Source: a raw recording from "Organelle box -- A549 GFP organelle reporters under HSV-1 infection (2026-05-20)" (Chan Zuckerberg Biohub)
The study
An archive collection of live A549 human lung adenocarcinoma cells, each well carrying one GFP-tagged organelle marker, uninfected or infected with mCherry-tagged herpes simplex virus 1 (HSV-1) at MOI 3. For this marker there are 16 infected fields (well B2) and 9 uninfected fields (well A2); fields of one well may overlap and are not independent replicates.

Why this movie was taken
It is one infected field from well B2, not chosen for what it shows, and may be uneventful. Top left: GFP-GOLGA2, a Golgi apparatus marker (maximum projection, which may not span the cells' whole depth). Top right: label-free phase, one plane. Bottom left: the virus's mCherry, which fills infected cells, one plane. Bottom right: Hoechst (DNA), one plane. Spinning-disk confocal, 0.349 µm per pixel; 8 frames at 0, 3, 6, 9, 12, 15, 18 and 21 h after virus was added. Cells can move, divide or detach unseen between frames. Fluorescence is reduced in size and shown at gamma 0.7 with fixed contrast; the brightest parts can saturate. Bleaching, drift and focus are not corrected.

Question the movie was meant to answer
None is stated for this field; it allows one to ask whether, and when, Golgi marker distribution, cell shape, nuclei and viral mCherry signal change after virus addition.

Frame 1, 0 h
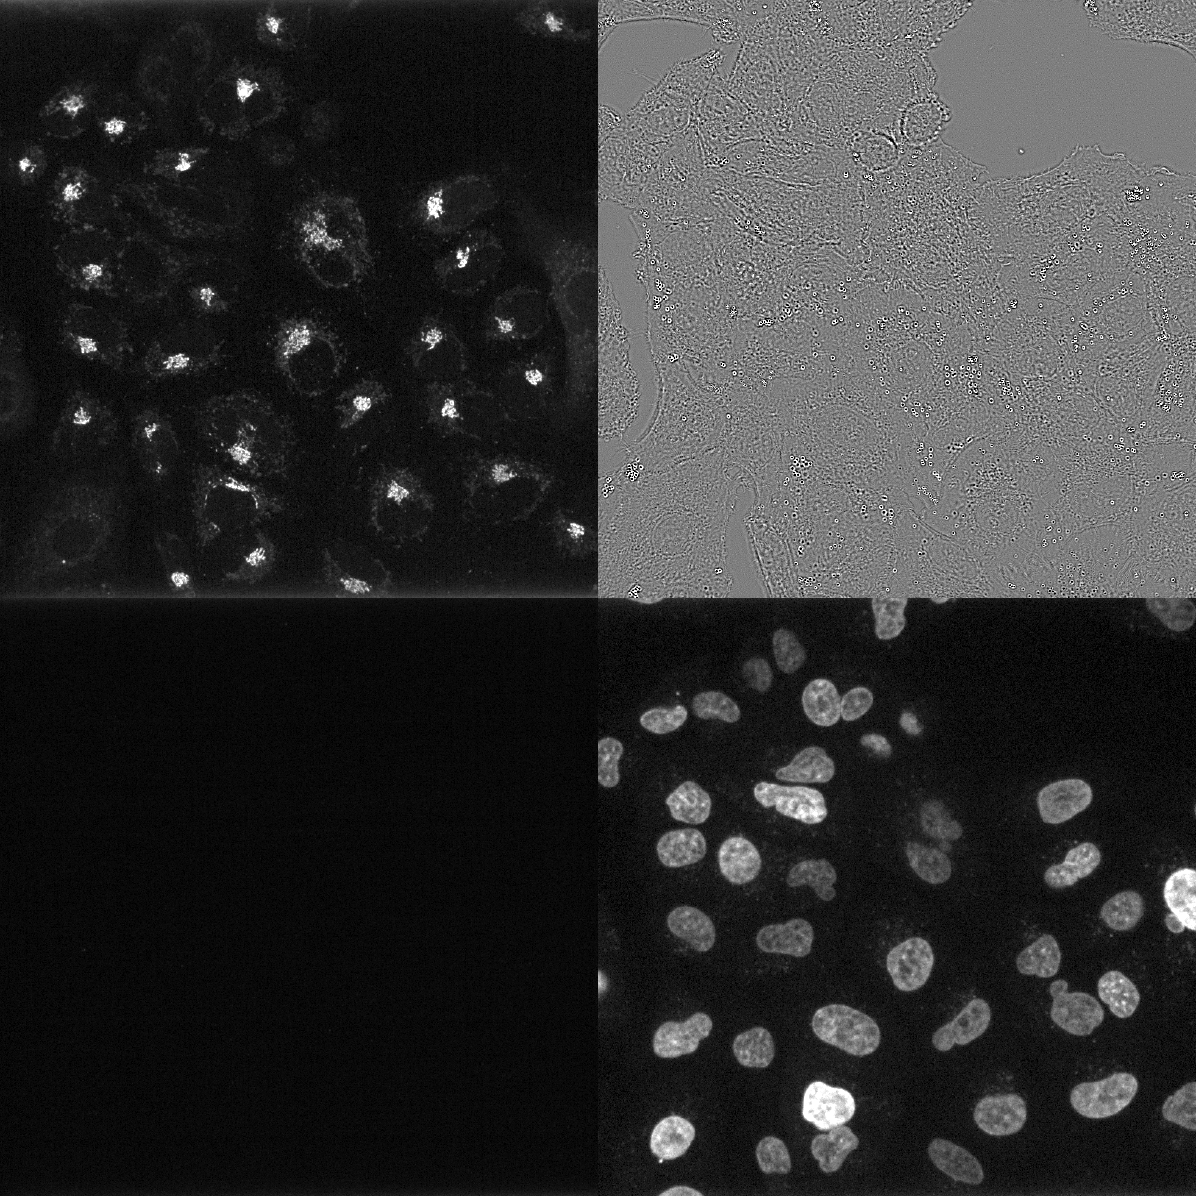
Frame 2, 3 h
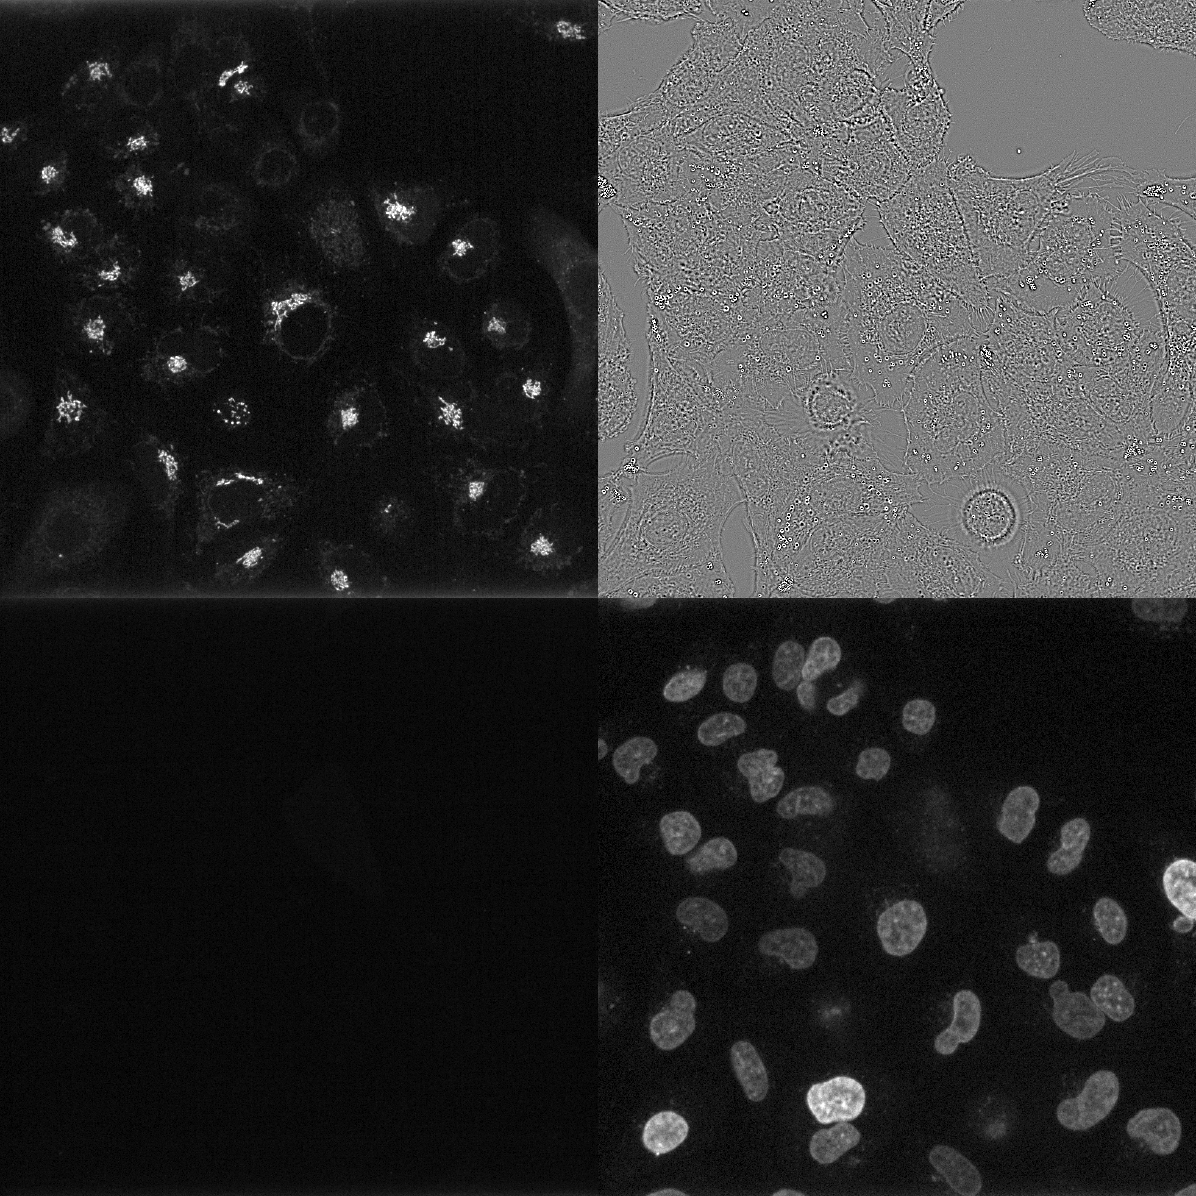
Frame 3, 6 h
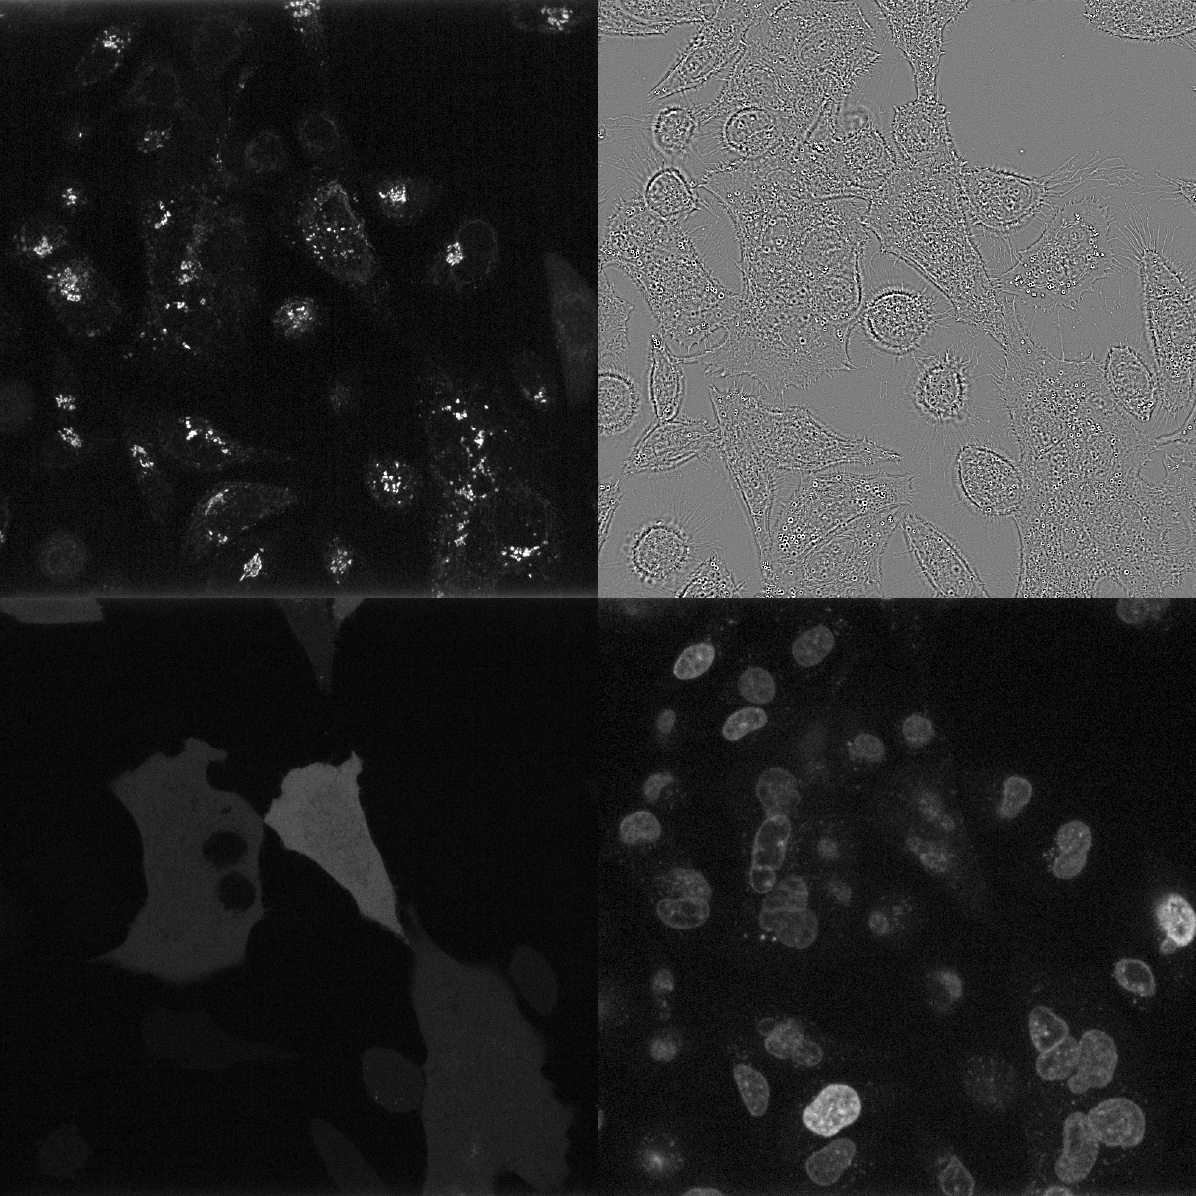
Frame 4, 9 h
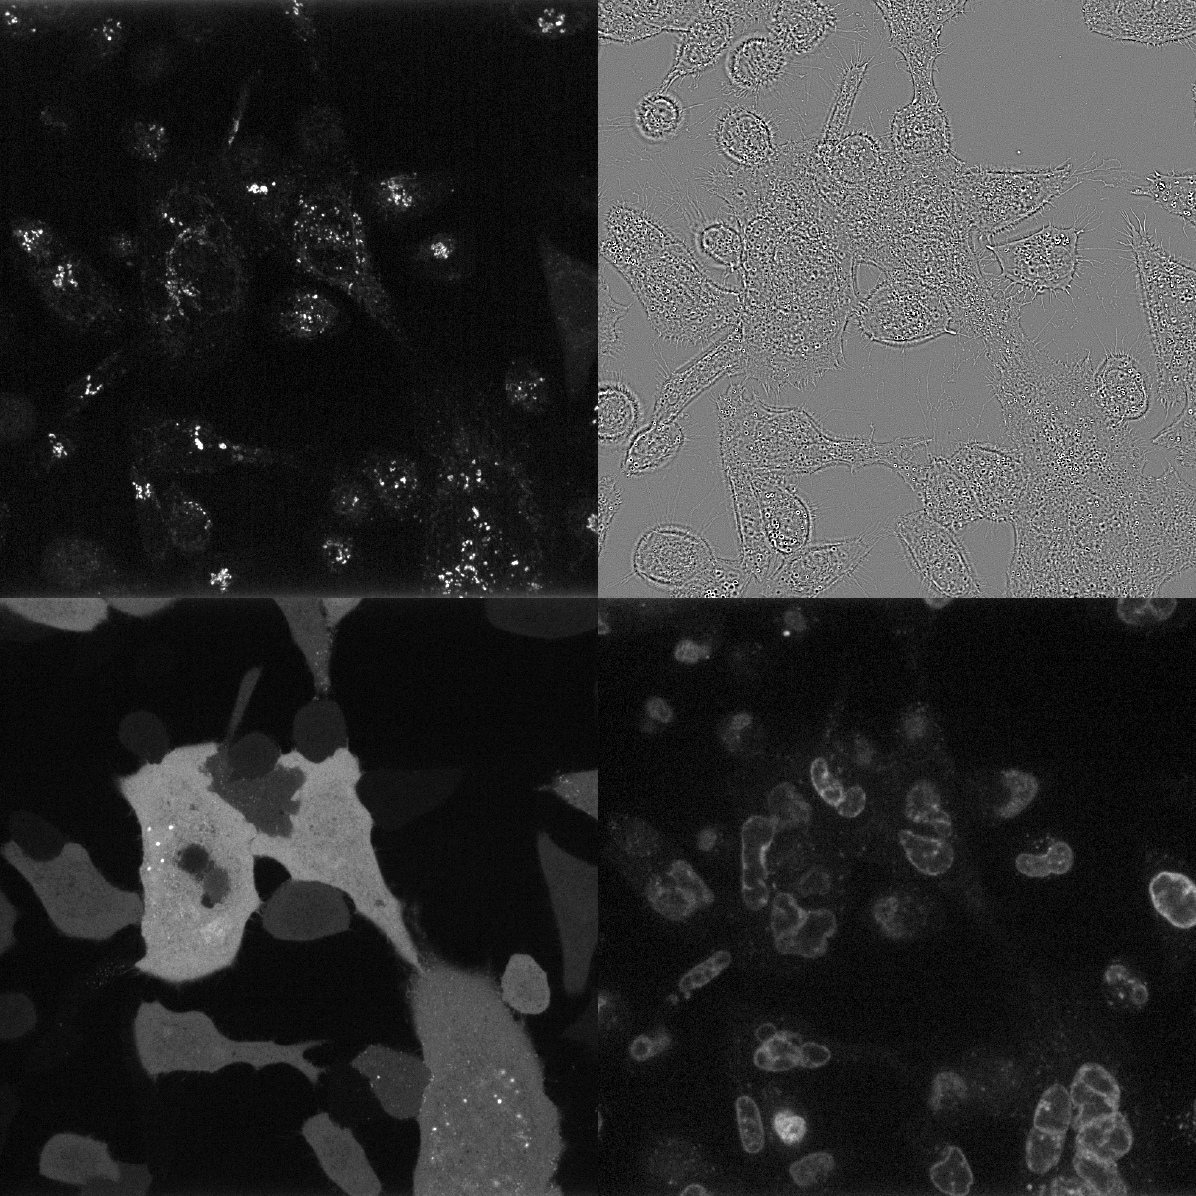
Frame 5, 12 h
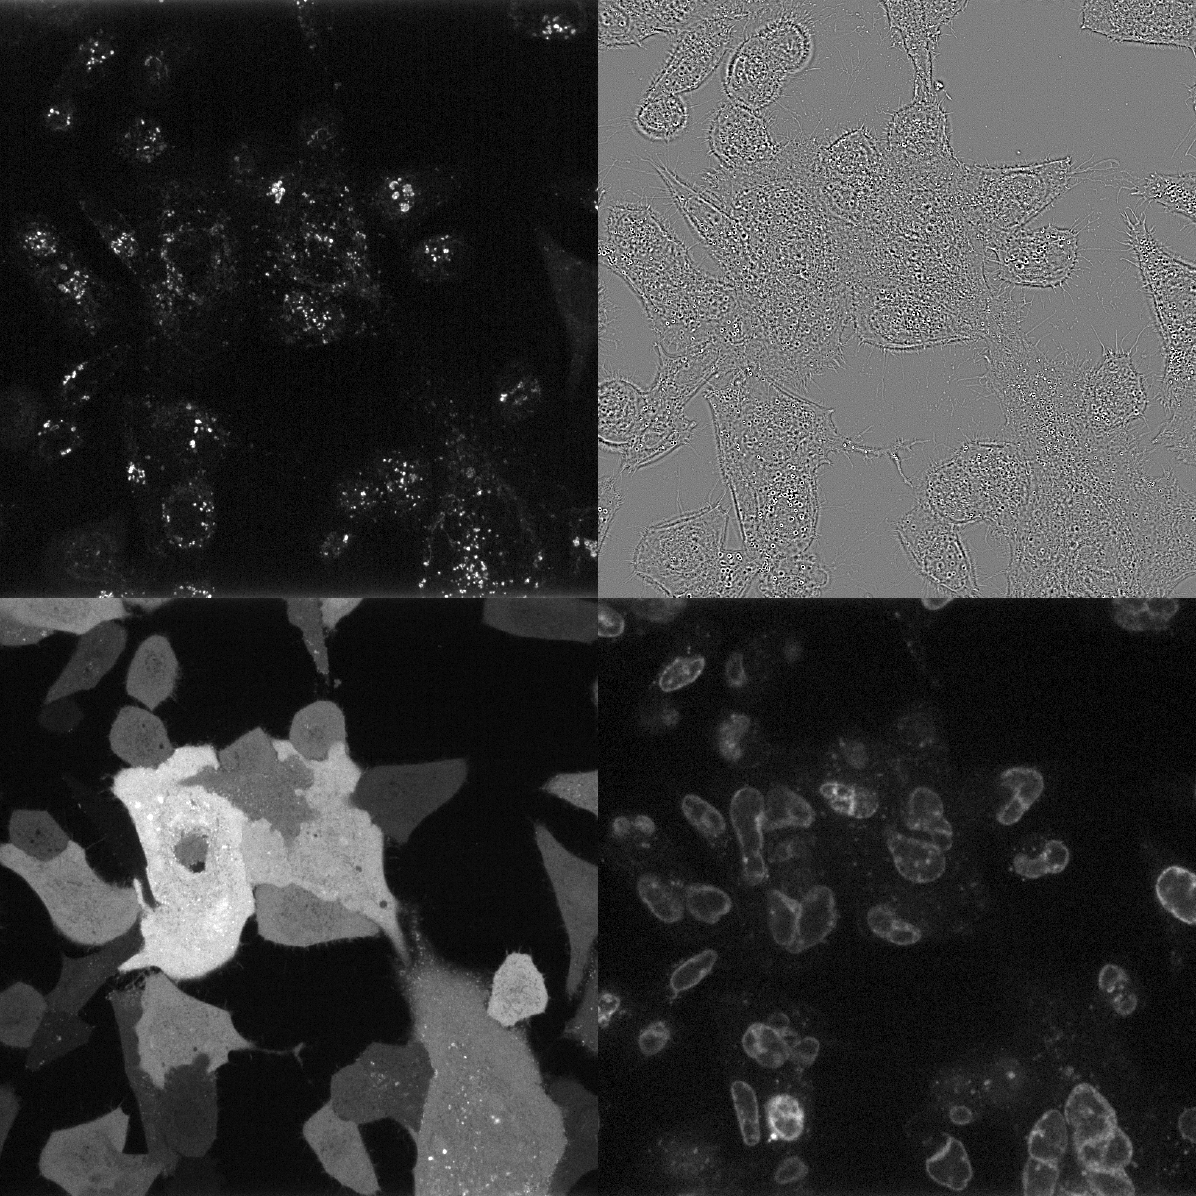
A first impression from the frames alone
Apparent cell fusion is complete by 6 h, when viral mCherry is still weak, and little clear fusion follows. Seen: nuclei that lay apart at 3 h sit in touching groups inside evenly mCherry-filled territories at 6 h. The brightest cells then keep sharp mCherry steps with their neighbours up to 21 h. Established: HSV fusion by newly made glycoproteins usually needs substantial viral expression; fusion-from-without by incoming virions is known for some HSV-1 strains at high dose. Inference: fusion here may be an early, brief event driven by input particles or by a short susceptible state, with later contacts refractory. Overlapping cells or cells already multinucleate are alternatives.

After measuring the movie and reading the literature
Two probable early cell fusions in herpes infection
In one field, two groups of roughly five lung cells each appear to have merged into shared giant cells between 3 and 6 hours after herpes virus was added, but without a membrane label this is inferred, and neither its cause nor an end to fusion after 6 hours is shown.

The untested part comes first. There is no membrane label, mixing assay, inhibitor or virus strain, so cell fusion is inferred and its cause is unknown.

Seen: two of two named territories in one field change between 3 and 6 h. In the corner, about five separate nuclei with separate compact Golgi become about five nuclei in touching groups, with scattered Golgi, inside one mCherry-filled area. Phase shows no internal border. The fill is flat (40-46) in the corner and 49-57 on the left at 6 h, and the corner stays flat at 9 and 12 h. The largest touching Hoechst object at 6 h is 893 um2, against 552 and 398 in two uninfected fields. Fusion is the likeliest reading. Overlap remains possible: mCherry is a single plane, the Golgi view is a projection, and left and wedge almost matched at 9 h and then diverged.

Other fields give limited support. None of three other infected fields exceeds the control maximum at 6 h by the cluster metric. By eye two of three hold a smaller three-nucleus territory, one with uneven levels. All share one well.

Fusion being complete by 6 h is not supported. The largest cluster in the main field grows to 1,351 um2 at 9 h, and clusters grow late in the three other infected fields, though swelling or crowding could contribute. Of five later contacts sampled by hand, one keeps a large step to 21 h; four narrow or nearly match. These could be late fusion or similar expression.

Weak viral expression before fusion is doubtful here. Multiplied by area, the two territories hold about half of the segmented mCherry at 6 h, as dilution of early expressers would give. But no founder is visible on the left, and the B_2_1 territory is dim at 6 h. Fusion by incoming particles is less likely because nuclei are still apart at 3 h; published examples act by 3 h, with another strain, dose and cells.

The nearest work opened is PMC5962101: drug-treated wild-type HSV-1 in Vero cells fuses in a window after about 4 h, and failure to fuse when drug is added at 8-10 h is attributed to rounding. What is left as new is only an apparent untreated A549 case. A refractory state is not shown.

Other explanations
1. Fusion from without by input virions (about 12%). For: dim territories, notably B_2_1; no left founder. Against: nuclei still apart at 3 h, whereas strain ANG path at MOI 50 gave visible fusion at 30-45 min and dramatic fusion by 3 h on CHO-nectin-2 cells. Different strain, dose and cells, so not excluded.
2. Overlapping or tightly packed separate cells (about 15%). For: one mCherry plane; mCherry-poor round patches lie within the left territory, so overlap does occur; left and wedge nearly matched at 9 h (390-411 v 327-364) in contact yet diverged, so equal level is not proof. Against: flat fill across the corner at 6, 9 and 12 h.
3. Cells already multinucleate (under 5% as main cause). For: wedge seems binucleate at 0 h; pairs in controls. Against: corner nuclei apart, with separate Golgi, at 3 h.
4. Refractory state after 6 h (about 10%). For: left/wedge step to 21 h. Against: 4 of 5 sampled contacts narrow or match; rounding is a simpler cause.
5. Display artefact: see tried_and_rejected.

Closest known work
PMC5962101 (opened in passages): nearest. Wild-type HSV-1 with salubrinal in Vero cells: no fusion if drug removed before 4 h, 50% when removed at 6 h; 50% when added at 6 h, none when added at 8-10 h, attributed to rounding. Same: a window after about 4 h. Differs: drug-induced, endpoint counts; it states that cell fusion rarely occurs in HSV-1 infections. Left as new: only an apparent case in untreated A549 cells, with an unknown strain.
PMC1779275 (opened in passages): fusion from without by ANG path; strain, dose, cells and timing differ.
PMC10892784 (opened in passages): defines fusion from without and its gB changes; other cells.
PMC5671993 (opened in passages): mCherry onset differs by more than 3 h among Vero cells at MOI 5; no fusion in passages read.
PMC13556964: syncytial review, matched passages gave no timing. PMC7948757: no match for the terms searched.

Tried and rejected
NOT RUN: per-nucleus tracking, an automatic count of later contacts in all fields, area x level in the other fields, and a step test calibrated on known neighbours; with the call limit almost reached they were left out.
PROJECTION AND EXCERPT: GFP is a maximum projection, so Golgi pieces from cells at different heights could look scattered in one area; mCherry and Hoechst are single planes, so a border above or below would be missed and nuclei can leave focus; 3 h sampling hides the event. Overlap could therefore produce part of the picture. Gamma was undone before levels were compared; at 3-9 h at most 0.01% of mCherry pixels saturate, but the left is saturated by 18 h.
FAILED: registration at 3-6 and 6-9 h gave implausible shifts (up to 97 px); drift there is unmeasured. Watershed at 9 h merged left and wedge, a false merge given the later step.
UNCLEAR: in B_2_1 a third point in or at the edge of the territory is lower (90 v 141-148 at 9 h; 165 v 342-378 at 12 h), so its even fill is not established. Right edge/corner matches at 15 h, but a separate brighter cell lies there at 18 h.
CORRECTED from my first version: it understated the later cluster growth and the contacts that narrow.

